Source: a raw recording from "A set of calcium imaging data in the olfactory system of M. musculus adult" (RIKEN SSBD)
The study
In vivo two-photon GCaMP imaging of the adult mouse olfactory system (sensory neuron cell bodies, their axon terminals in glomeruli, and mitral/tufted cells), comparing activity during nasal airflow (natural breathing, artificial sniffing or continuous flow) and during odors at several dilutions.

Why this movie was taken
It is one full-field odor trial of many. A living, tracheotomized mouse receives artificial sniffing (one cycle per 0.6 s, inferred) and phenethylamine, 1:1000 (dilution from the file name). GCaMP3, brighter when calcium rises, reports mitral/tufted cells (dendrites in glomeruli, inferred). Both panels show the same 509 x 509 µm field, 1.99 µm per pixel. Left: fluorescence, gray. Right: dF/F against the mean of 48-53 s; black no change, red +30%, yellow +80%, white +150% or more, blue -25%, cyan -50%. 88 frames, 0.429 s apart, cover 39.9-77.3 s of an 81 s recording. Odor times are not recorded; onset near 55 s is only inferred from sampled trials of this series. A 3-frame running mean and 4 µm blur (dF/F) limit detail; no motion or bleaching correction; single sniffs are not resolved, and flicker may be aliasing.

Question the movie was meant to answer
Does mitral/tufted cell calcium change around the odor period, and if so where, when and in which direction?

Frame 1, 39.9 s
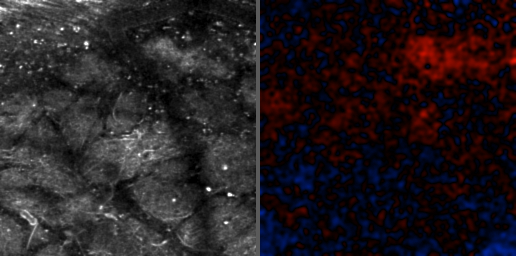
This is the dorsal surface of the olfactory bulb, where the rounded patches, roughly 60-170 µm across, are probably glomeruli packed with mitral/tufted cell dendritic tufts; the largest may hold more than one glomerulus. The darker seams between them probably hold unlabelled periglomerular cells and blood vessels, and the fine bright strands are probably dendrites. In other work, each glomerulus gathers axons from sensory neurons sharing one receptor type. Their glutamate excites the tufts, calcium enters, and GCaMP3 brightens, while local interneurons restrain release and firing, so an odor can also lower activity. Airflow alone can drive these cells, partly because sensory neurons respond to mechanical pressure, so artificial sniffing keeps an ongoing rhythm running. Phenethylamine, a volatile amine, activates certain trace amine-associated receptors, some of whose glomeruli lie dorsally (PMC9437035); the trial asks which tufts it excites or suppresses.

Now, probably well before odor, most glomeruli sit near their 48-53 s reference level, with only patchy, weak deviations. One elongated glomerular region is modestly higher, by about 10-20%, and a smaller central patch is slightly raised, while glomeruli in the two opposite corners are about 5-10% lower. These differences may reflect fluctuating sniff-driven or spontaneous activity, which this first frame shows more strongly because it averages only two scans. Resting brightness itself mostly reflects indicator expression and dendrite density, not activity.

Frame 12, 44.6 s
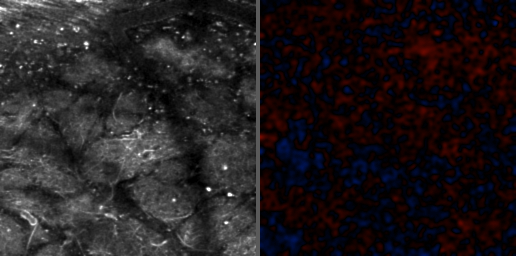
The mitral/tufted tufts hold a fluctuating baseline, with no large or lasting rise or fall in calcium. The elongated glomerular region that stood 10-20% high loses most of that excess within about 1 s, then regains a little at 41.6, 42.9 and 44.6 s, by about 4-6% each time. Glomeruli in the far corner tend to do the opposite, dipping at first and brightening by about 4-8% near 40.8, 42.0 and 43.8 s.

The tissue barely shifts, so slow drift is a poor explanation for this back-and-forth. Its spacing of roughly 1.3-1.7 s fits a 0.6 s sniff sampled every 0.429 s, which would alias to about 1.5 s, so airflow-driven calcium pulses probably contribute. The 3-frame mean removes about four-fifths of such a rhythm, so the true swings are several times larger than they look. The opposite signs need not mean inhibition: if the field is scanned line by line, distant glomeruli are caught at different sniff phases. Any odor response must outlast or exceed this baseline.

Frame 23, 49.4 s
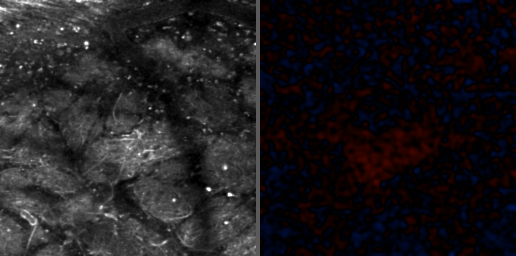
The mitral/tufted tufts are still in their fluctuating baseline, but one large central glomerulus now swings as a unit. Its calcium signal sits about 2% below reference at 48.5 and 48.9 s and about 5% above it at 49.4 s, and the rise fills the glomerulus's own outline. Tufts within it therefore probably rise and fall together. In other work, sister mitral/tufted cells share sensory input and are coupled by gap junctions and glutamate spillover, which would synchronize them.

The neighbour across the dark seam, caught on the same scan lines, stays near reference at 49.4 s, so scan timing alone does not explain the difference. That glomerulus is probably driven less by airflow, although differences in spontaneous bursting remain possible. The elongated region loses its small excess, and a far-corner glomerulus brightens only briefly at 46.8 s. None of this lasts, and all of it probably precedes odor, so it is not evidence of an odor response.

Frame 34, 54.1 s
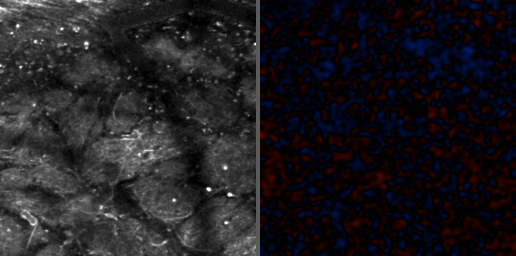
The mitral/tufted tufts are still cycling around baseline, with no sustained calcium change by 54.1 s. The large central glomerulus loses its 49.4 s excess by 50.2 s, dips about 3% below reference at 51.9 s, rises slightly above it at 52.4 s, dips again at 53.2 s and is near reference at 54.1 s. Because the 51.9 s dip fills much the same outline as the earlier rise, it strengthens the case that tufts in this glomerulus change together.

The dips need not mean inhibition. The reference averages peaks and troughs over 48-53 s, so a trough between airflow-driven pulses, when calcium is being cleared, would read as negative. The elongated region is raised by about 2% at 50.2 and 51.9 s, while the central glomerulus is low, then falls slightly below reference at 54.1 s. Different sniff phases sampled along the scan could explain this. These small, reversing swings of a few percent set the noise floor for any odor response.

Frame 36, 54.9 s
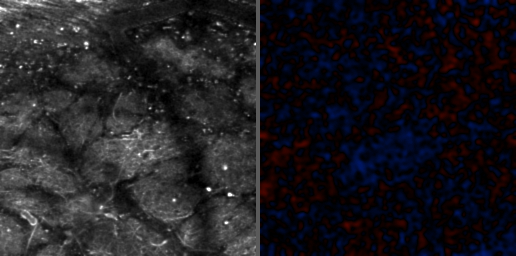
The mitral/tufted tufts of the large central glomerulus enter another shared trough, with no odor-driven rise in any glomerulus. Their GCaMP3 signal goes from near reference at 54.1 s to about 3% below it at 54.5 s and about 4% below at 54.9 s. The dip fills most of the glomerulus, while the round neighbour across the seam stays mixed around reference. Because the running mean blends adjacent frames, two low frames in a row do not show a lasting suppression.

This dip follows those at 51.9 and 53.2 s by roughly the same interval, as aliased sniffing predicts. Over the baseline as a whole, the rhythm's phase also slips steadily from one edge of the field to the other, by about 260°, against 257° expected if every glomerulus pulses with the 0.6 s sniff and is simply scanned later. The central and elongated regions are therefore probably not opposed in activity but sampled at different sniff phases. The rhythm is strong in the central and corner glomeruli and almost absent elsewhere, so airflow drives some glomeruli far more than others, and rhythmic tissue movement is an unlikely cause. Early odor-evoked inhibition of the central glomerulus is possible, but the dip is no deeper than its baseline swings.

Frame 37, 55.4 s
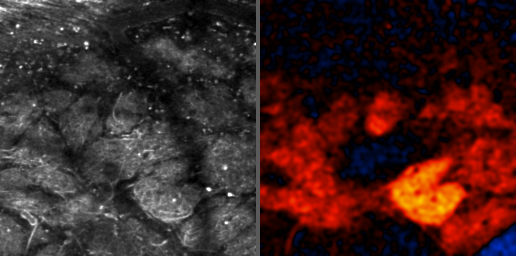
The mitral/tufted tufts now respond abruptly, and the timing makes this very probably the odor response. In one frame interval, the glomerulus adjoining the large central one goes from near reference to about 40-60% above it, and its dendritic strands brighten. Many surrounding glomeruli rise by roughly 15-25%, while the elongated region and the tissue beyond it stay near baseline. Phenethylamine-sensitive sensory neurons probably drive the strongest glomerulus directly. The weaker, wider rise may reflect other receptors recruited at this concentration, or spread of excitation and out-of-focus light.

The large central glomerulus stays about 2% low, no deeper than its baseline swings. A corner glomerulus, however, drops to about 10-15% below reference within a sharp border. Interneurons recruited by its active neighbours could inhibit it, or the odor could reduce its own sensory input. The mixed directions and fixed outlines argue against a general focus shift. Since the running mean draws on adjacent frames, the true rise is probably steeper and falls between this frame and the next, and its persistence is still untested.

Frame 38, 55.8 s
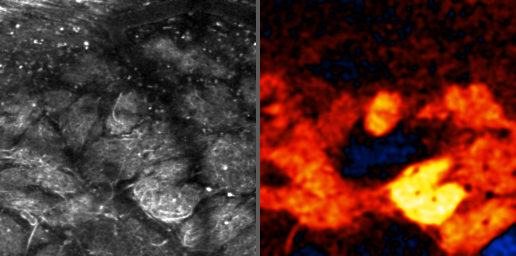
The mitral/tufted response strengthens and remains patterned by glomerulus. In the strongest glomerulus, GCaMP3 climbs from about 40-60% to roughly 80-110% above reference, nearly uniformly across both lobes, as expected if its tufts share potent sensory input. A small round glomerulus beyond the large central one reaches about 40-60%, and many others about 30-50%. The 3-frame mean could turn one rapid onset into this stepwise climb, so it need not mean a second sniff added more drive.

The large central glomerulus stays only about 3% low between two strongly active neighbours, which weakens my earlier suggestion that out-of-focus light spread explains the wider rise. It has been low since 54.5 s, missing the rebound that ended its earlier dips, but this is still within its baseline range, so odor-evoked suppression remains a guess here. The corner glomerulus holds at about 10-15% below reference, a firmer decrease. The elongated region is only slightly raised, by about 6%.

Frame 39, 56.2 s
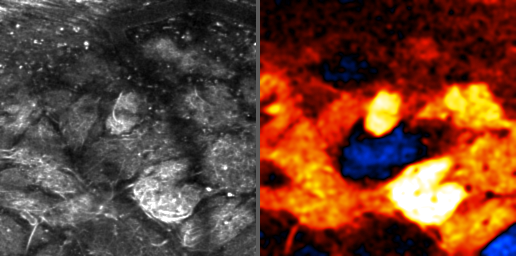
The mitral/tufted tufts keep gaining calcium while suppression of the large central glomerulus becomes convincing. Over half of the strongest glomerulus now reaches the 150% display limit, so its peak can no longer be read. The small round glomerulus roughly doubles, from 40-60% to about 90-125%, and another distant glomerulus climbs to about 70-90%. A single abrupt onset smoothed over three frames would give roughly equal steps, so the small glomerulus's larger late step suggests a later or still-growing response, perhaps from another sniff or from a favourable sampled sniff phase. The elongated region joins in weakly, reaching about 15%.

The central glomerulus falls to about 9% below reference, beyond its baseline swings, and the drop reaches up to the excited neighbours. The corner glomerulus deepens to about 20% low. Odor-recruited periglomerular or short-axon interneurons could suppress their ongoing airflow-driven activity, but reduced glutamate input is at least as likely: in other work, suppressed mitral/tufted calcium nearly always came with reduced glutamate on the same glomerulus (PMC8059884). Opposite changes across such sharp borders make a shared focus shift unlikely.

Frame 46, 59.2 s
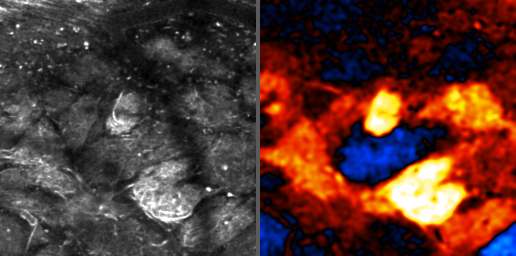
The odor response passes its peak and separates into sustained and fading glomeruli. Tufts in the strongest glomerulus are most clipped near 57.1 s and ease to about 115-150% by 59.2 s, though clipping hides the true peak. The small round glomerulus peaks near 56.7-57.1 s, then slips to about 85-125%. Weaker responders fade sooner: the round neighbour across the seam falls from about 50% to 15-25%, while the group on the other side of the central glomerulus still holds about 35-55%. The elongated region is briefly recruited too, reaching about 17% at 56.7 s before sinking to about 4%, with parts below reference. Such different time courses suggest glomerulus-specific sensory adaptation or growing inhibition, probably with sensitive receptors sustaining the strongest responses; odor offset is unknown.

The large central glomerulus deepens to about 14% low without rebounding, so sustained suppression now looks much likelier than a sniff trough. The corner glomerulus reaches roughly 30% below reference, and another at the opposite corner, slightly raised at first, turns negative at 56.7 s and settles about 12% low. A glomerulus at the field edge instead creeps up to about 13%.

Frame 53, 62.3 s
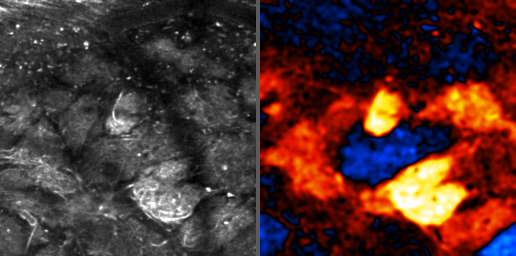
The odor response settles into a plateau that sags slowly, with the same glomeruli excited and suppressed. Part of the strongest glomerulus stays at the display limit until about 60-61 s, but by 62.3 s it reads about 100-135%. The small round glomerulus eases from about 105% to 90% on average, and the group beside the central glomerulus from about 43% to 33%. GCaMP3 signals usually decay within about a second once calcium is cleared, so signals this large suggest that odor input, or activity it started, is still continuing. The gradual loss probably reflects sensory neuron adaptation, which other work found to explain most weakening of glomerular responses after a 30 s odor (PMC4585128). Bleaching is a poorer explanation, since the suppressed glomeruli do not deepen in parallel.

The large central glomerulus stays about 14% low and the corner glomerulus about 30% low, without the rebounds of baseline. The elongated region returns to reference. The field-edge glomerulus runs against the trend, climbing slowly to about 18%, as a response that facilitates with repeated sniffs, or is slowly released from suppression, would do.

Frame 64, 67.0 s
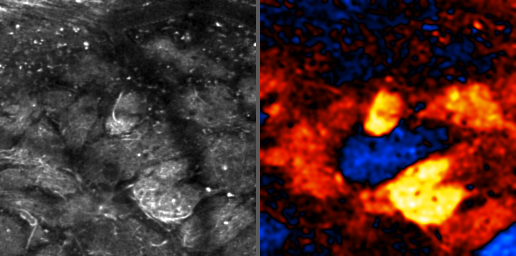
The mitral/tufted response remains on its plateau about 11-12 s after onset, with no strong response reversing and no clear sign of offset. The strongest glomerulus now lies below the display limit, at about 80-110% above reference, and the small round glomerulus eases to about 55-95%. This loss is much slower than the onset, as expected if odor input continues while sensory neurons adapt; activity outlasting the odor remains possible. The field-edge glomerulus keeps building, to about 25%.

The group beside the central glomerulus is slightly stronger at 63.1, 64.8 and 66.1 s than between those times. During odor that aliased sniff rhythm appears in the excited glomeruli, including the strongest one, where baseline showed almost none, so each sniff probably delivers a pulse of odor drive. In the suppressed glomeruli the opposite happens: the rhythm shrinks to less than half in the central glomerulus and to about a quarter in the corner one. Odor therefore probably removes airflow-driven activity from these glomeruli rather than merely lowering a steady level. The central glomerulus stays about 14% low, and the corner one eases only from about 30% to 26% low.

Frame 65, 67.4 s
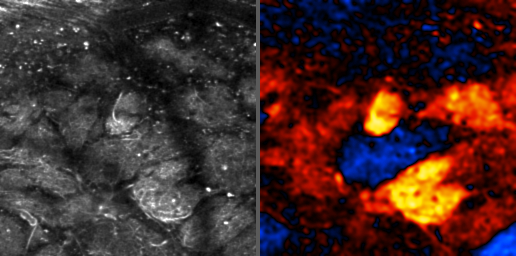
The excited mitral/tufted tufts lose calcium together in one frame interval, which may be the first sign of odor offset. The group beside the central glomerulus falls from about 30% to 17% above reference across its whole area. The strongest glomerulus drops from about 95% to 70%, a step larger than its plateau fluctuations, and the corner glomerulus beyond it from about 26% to 16%; the small round one eases only slightly. Because several separate glomeruli decline at once, sensory drive is probably weakening, either as odor leaves the nose or in a trough between airflow-driven pulses. One step cannot fully separate these, and the 3-frame mean would soften a true offset.

The large central glomerulus remains about 13% low and the suppressed corner one about 25% low. Neither clearly rebounds, so their suppression is not visibly lifting yet. Their nearly unchanged level also argues against a field-wide brightness loss as the cause of the decline.

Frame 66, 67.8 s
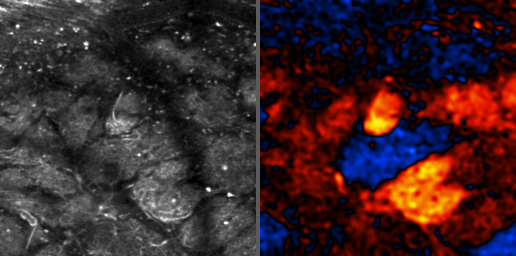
Excitation is now withdrawing from the mitral/tufted tufts, making odor offset the likelier reading of the previous drop. The strongest glomerulus falls from roughly 70% to 45-60% above reference across both lobes, far faster than its slow plateau sag and to its lowest level since the first frame of the response. The small round glomerulus slips to about 40-65%, one part fading more than the other, and the distant responder across the seam drops to about 25-35%. Sensory neurons are probably releasing less glutamate as odor clears, so calcium is being pumped out faster than it enters. A sniff trough could add to this, and the running mean spreads the decline over several frames.

The suppressed glomeruli now part ways. The corner one starts to recover in step with this withdrawal, from about 25% to 17% low, as expected if whatever suppresses it ends with the odor. The large central glomerulus stays about 14% low, perhaps because residual excitation still drives interneurons onto it, or because its airflow-driven activity recovers more slowly. The field-edge glomerulus edges up to about 30%.

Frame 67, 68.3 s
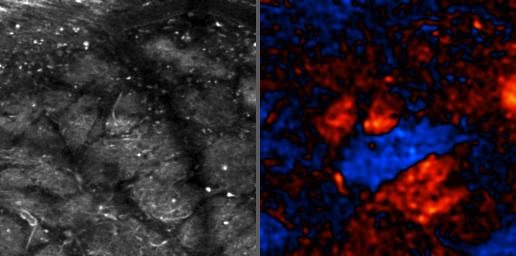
Odor drive to the mitral/tufted tufts is now collapsing, which settles 67.4 s as the probable start of offset rather than a sniff trough. The strongest glomerulus falls from about 45-60% to 15-30% above reference, the small round one to about 10-30%, and the broad responder across the seam nearly to reference. Calcium clearance and GCaMP3 decay, smoothed by the running mean, can explain this speed once glutamate input stops.

The withdrawal is not uniform. A glomerulus beside the small round one, excited during odor, keeps its 20% or so and brightens in its core, while one at the field edge continues its rise to about 35%. Release from lateral inhibition could produce offset responses in both, although a sampled sniff phase could contribute in the first. Several weakly excited areas slip just below reference.

The suppressed corner glomerulus recovers further, to about 12% low. The large central glomerulus stays about 16% low beside its fading neighbours, so its suppression outlasts much of their excitation. Slow interneuron inhibition or delayed recovery of its airflow-driven firing could explain that.

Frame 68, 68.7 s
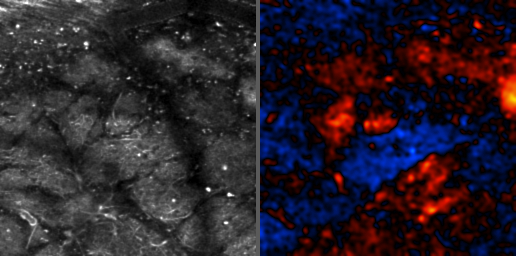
The withdrawal of odor drive slows as the excited mitral/tufted tufts near baseline, while other glomeruli start to rise. The strongest glomerulus falls to about 12% above reference on average and breaks into patches, with spots near 35-40%. The small round one holds about 20-25% on the side facing the central glomerulus and falls to reference elsewhere, so dendrites within a glomerulus probably clear calcium or lose input unevenly. The round neighbour across the seam slips about 5% below reference, perhaps through lingering inhibition.

The edge glomerulus climbs from about 35% to 43%, and the elongated region, flat late in the odor, reaches about 10%. Release from inhibition could cause these offset rises. However, the elongated region's rise is only slightly above its baseline swings, so airflow drive at a favorable sniff phase could also explain it.

The suppressed corner glomerulus is nearly back to reference, about 3% low, having recovered while odor drive collapsed. The central glomerulus eases only to about 12% low and the opposite corner stays about 10% low, so suppression lifts at a different pace in each.

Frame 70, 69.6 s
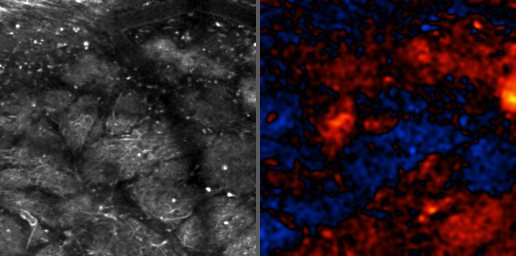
The bulb moves from losing odor drive to rebalancing: excitation keeps draining while suppression lifts. The large central glomerulus eases in successive frames from about 12% to roughly 6% below reference, so inhibition is weakening or airflow-driven activity is returning. The corner glomerulus that was most suppressed is already about 8% above reference, but the opposite corner remains about 10% low, so recovery differs from one suppressed glomerulus to another. In the strongest glomerulus, calcium falls to about 8%, except along a few dendritic spots near 30%, and the small round one drops to a few percent, with about 11% left in one part.

A corner glomerulus beyond the strongest one, excited by odor but near reference at 68.7 s, climbs to about 18% across its outline. Release from inhibition could produce this rebound, but a return of airflow drive would look similar. Its neighbour across the seam sits about 7% low, so local circuits are probably recovering at different rates, and a shared focus shift is less likely. The edge glomerulus holds its offset rise at about 45%, and the elongated region stays modestly raised, at about 14%.

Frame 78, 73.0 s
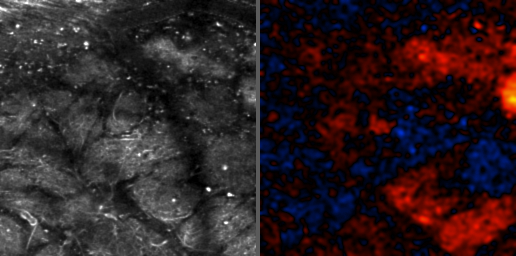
The bulb is settling into a new post-odor pattern, as suppression fades and some mitral/tufted tufts gain calcium late. The strongest glomerulus drains to about 6% above reference by 70-71.3 s, its bright dendritic spots fading, then climbs again to about 12% by 73.0 s, mainly along its side away from the still-low neighbour. This second rise may be returning airflow drive or a delayed rebound from inhibition; the tissue shows too little movement for a shift to explain it readily.

The corner glomerulus beyond it has stayed at about 17-24% since 69.6 s. Lasting more than 3 s, its rise now looks less like a single sampled sniff phase and more like a true offset response. The edge glomerulus also holds, at about 40-45%. The large central glomerulus recovers to within about 3% of reference, its sniff rhythm visible again, as expected if suppression is wearing off. The opposite corner, still about 10% low at 70.4 s, recovers later and crosses to just above reference at 72.5-73.0 s. The riser beside the small round glomerulus falls by about half, so its offset response was brief.

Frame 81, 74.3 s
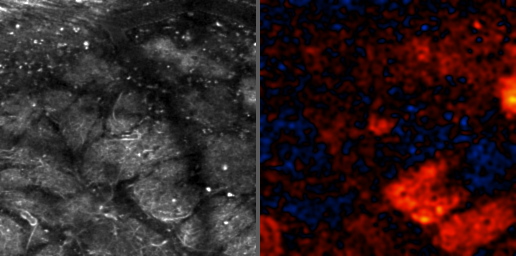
The strongest glomerulus's mitral/tufted tufts enter a second, slower phase of activation. Calcium climbs steadily from about 12% to 24% above reference, with a few dendritic spots near 45%, and spreads from the earlier crescent across most of the glomerulus. That filling-in, with the tissue nearly still, argues against a small shift as the cause. The climb has lasted about 2.5-3 s, nearly two aliased sniff cycles, so it is probably a real delayed response. Rebound from inhibition, stronger airflow drive or residual odor re-entering the airflow could each produce it.

The rise is local. The still-low neighbour stays about 4% below reference, while the elongated region eases from about 17% to 12%. The corner and edge glomeruli hold their offset rises at about 20% and 40%. The opposite corner climbs to about 10-20% above reference, perhaps also rebounding. The large central glomerulus fluctuates close to reference, so its suppression has largely worn off.

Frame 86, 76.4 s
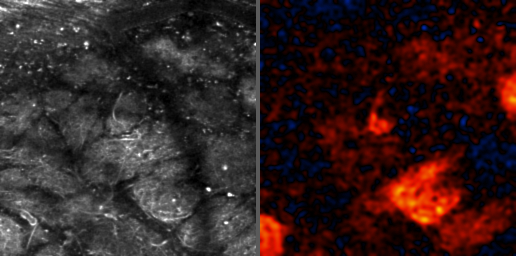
The late activation of the strongest glomerulus keeps building, so odor withdrawal has not returned this circuit to rest. Its GCaMP3 signal climbs from about 24% to 33% above reference, with dendritic spots near 55-60%. The rise has lasted about 5 s without clearly reversing, unlike aliased sniff pulses. Recovery from feedback inhibition or sensory adaptation, met by airflow or residual odor, could produce it.

Offset responses are diverging. The opposite corner, suppressed during odor, strengthens from about 13% to 33%, mostly in one step near 75.5 s, as rebound from inhibition would allow. The corner glomerulus beyond the strongest one varies between about 15% and 21%, and the edge glomerulus starts to slip, from about 45% to 36%. In the small round glomerulus, the retained patch reaches about 25-35%, and a thin strand, probably a dendrite, brightens with it. That strand also brightened strongly during odor, and the tissue is nearly still, so calcium entry restricted to part of the glomerulus is more likely than a focus shift, though not proven. The central glomerulus only fluctuates near reference.

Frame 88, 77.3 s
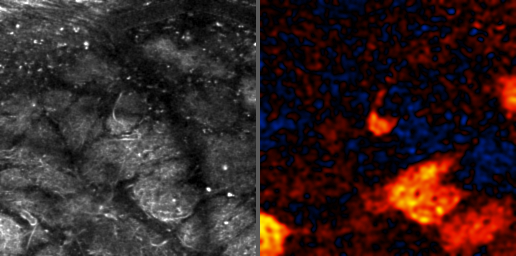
The bulb ends the movie still active, with late calcium rising in several mitral/tufted glomeruli well after probable odor offset. The strongest glomerulus builds to about 43% above reference, its brightest dendritic spots near 70%. The opposite corner, suppressed during odor, climbs faster, from about 33% to 45-75%. Rebound from inhibition fits that reversal, although returning airflow drive or residual odor could explain it too. The corner glomerulus beyond the strongest one reads about 27%, and the elongated region returns near baseline.

The last frame averages only two scans, so it passes about three times more of the sniff rhythm than the frames before it. Its sudden steps, including much of the opposite corner's final jump and the corner glomerulus's rise, may therefore be sniff phase rather than new activity. The large central glomerulus moves from about 5% above reference to 1% below it, within its baseline swings, so it gives no sign of renewed inhibition. Calcium therefore changed in both directions, glomerulus by glomerulus, and had not returned to rest.

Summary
Mitral/tufted dendrites gather sensory input within glomeruli, and local interneurons adjust it. GCaMP3 reports their calcium, not spikes or inhibition directly. From 39.9 to 54.9 s, most tufts fluctuated by a few percent around reference. The phase of this rhythm slipped across the field by about 260°, as expected (257°) if glomeruli pulse with the 0.6 s sniff and are scanned one line at a time. The central and corner glomeruli carried it; the future strongest responder did not.

At 55.4 s that glomerulus jumped about 50%, with over half its area at the 150% limit by 56.2 s, while many others rose less. The large central glomerulus fell to about 14% below reference and one corner to about 30% below, and their sniff rhythm shrank by half or more. The elongated region rose only briefly, to about 17%.

Excitation sagged slowly until 67.0 s, as expected if sensory neurons adapt (PMC4585128), then collapsed from 67.4 to 68.7 s, probably at odor offset. The suppressed corner recovered over the same second or so, the central glomerulus by about 70-73 s, and the opposite corner, about 10% low, only after 72 s. The strongest glomerulus climbed again from about 71.7 s to 43%, and the opposite corner reversed to about 60% above reference by 77.3 s.

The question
Yes: calcium changed in both directions, glomerulus by glomerulus. Increases began at 55.4 s and built through 57.1 s. The central glomerulus and two corners were suppressed until odor drive ended or later, and late increases remained at 77.3 s.

The movie answers where, when and in which direction clearly for large changes. Two companion trials of the same field and odor repeat the onset, the offset, the same excited and suppressed glomeruli, and the late rises, so these are tied to the trial's timing rather than chance or drift. Odor times are not recorded, there is no solvent control, the strongest peak is clipped, and single sniffs are unresolved. It therefore cannot prove that phenethylamine caused each change, or that the decreases are synaptic inhibition.

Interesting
1. The glomeruli driven most clearly by airflow before odor, the central one and a corner, were the ones suppressed, and they lost much of their sniff rhythm. Lateral inhibition may silence airflow-driven activity, but other work found suppressed mitral/tufted calcium nearly always matched by reduced glutamate (PMC8059884), so weaker sensory input is a strong rival. Decrease: confident; mechanism: low. Test: image glutamate or sensory terminals in the same glomeruli, and stop nasal airflow.

2. Glomeruli left the odor at different times: one corner recovered as excitation collapsed, the edge glomerulus ramped up during odor and reached about 45% at offset, the strongest glomerulus rose again, and the opposite corner reversed sign. Rebound, returning airflow drive or residual odor could each contribute. Rises: confident; cause: low. Test: measure odor concentration in the nose, lengthen the recording and vary odor duration and airflow.

3. The small round glomerulus kept calcium in one part at 68.7 and 77.3 s, with a strand, probably a dendrite, that also responded during odor. Its tufts may work as separate compartments, or the outline may hold two glomeruli. Moderate confidence. Test: fast volumetric imaging of sparsely labelled cells with a calcium-independent marker.

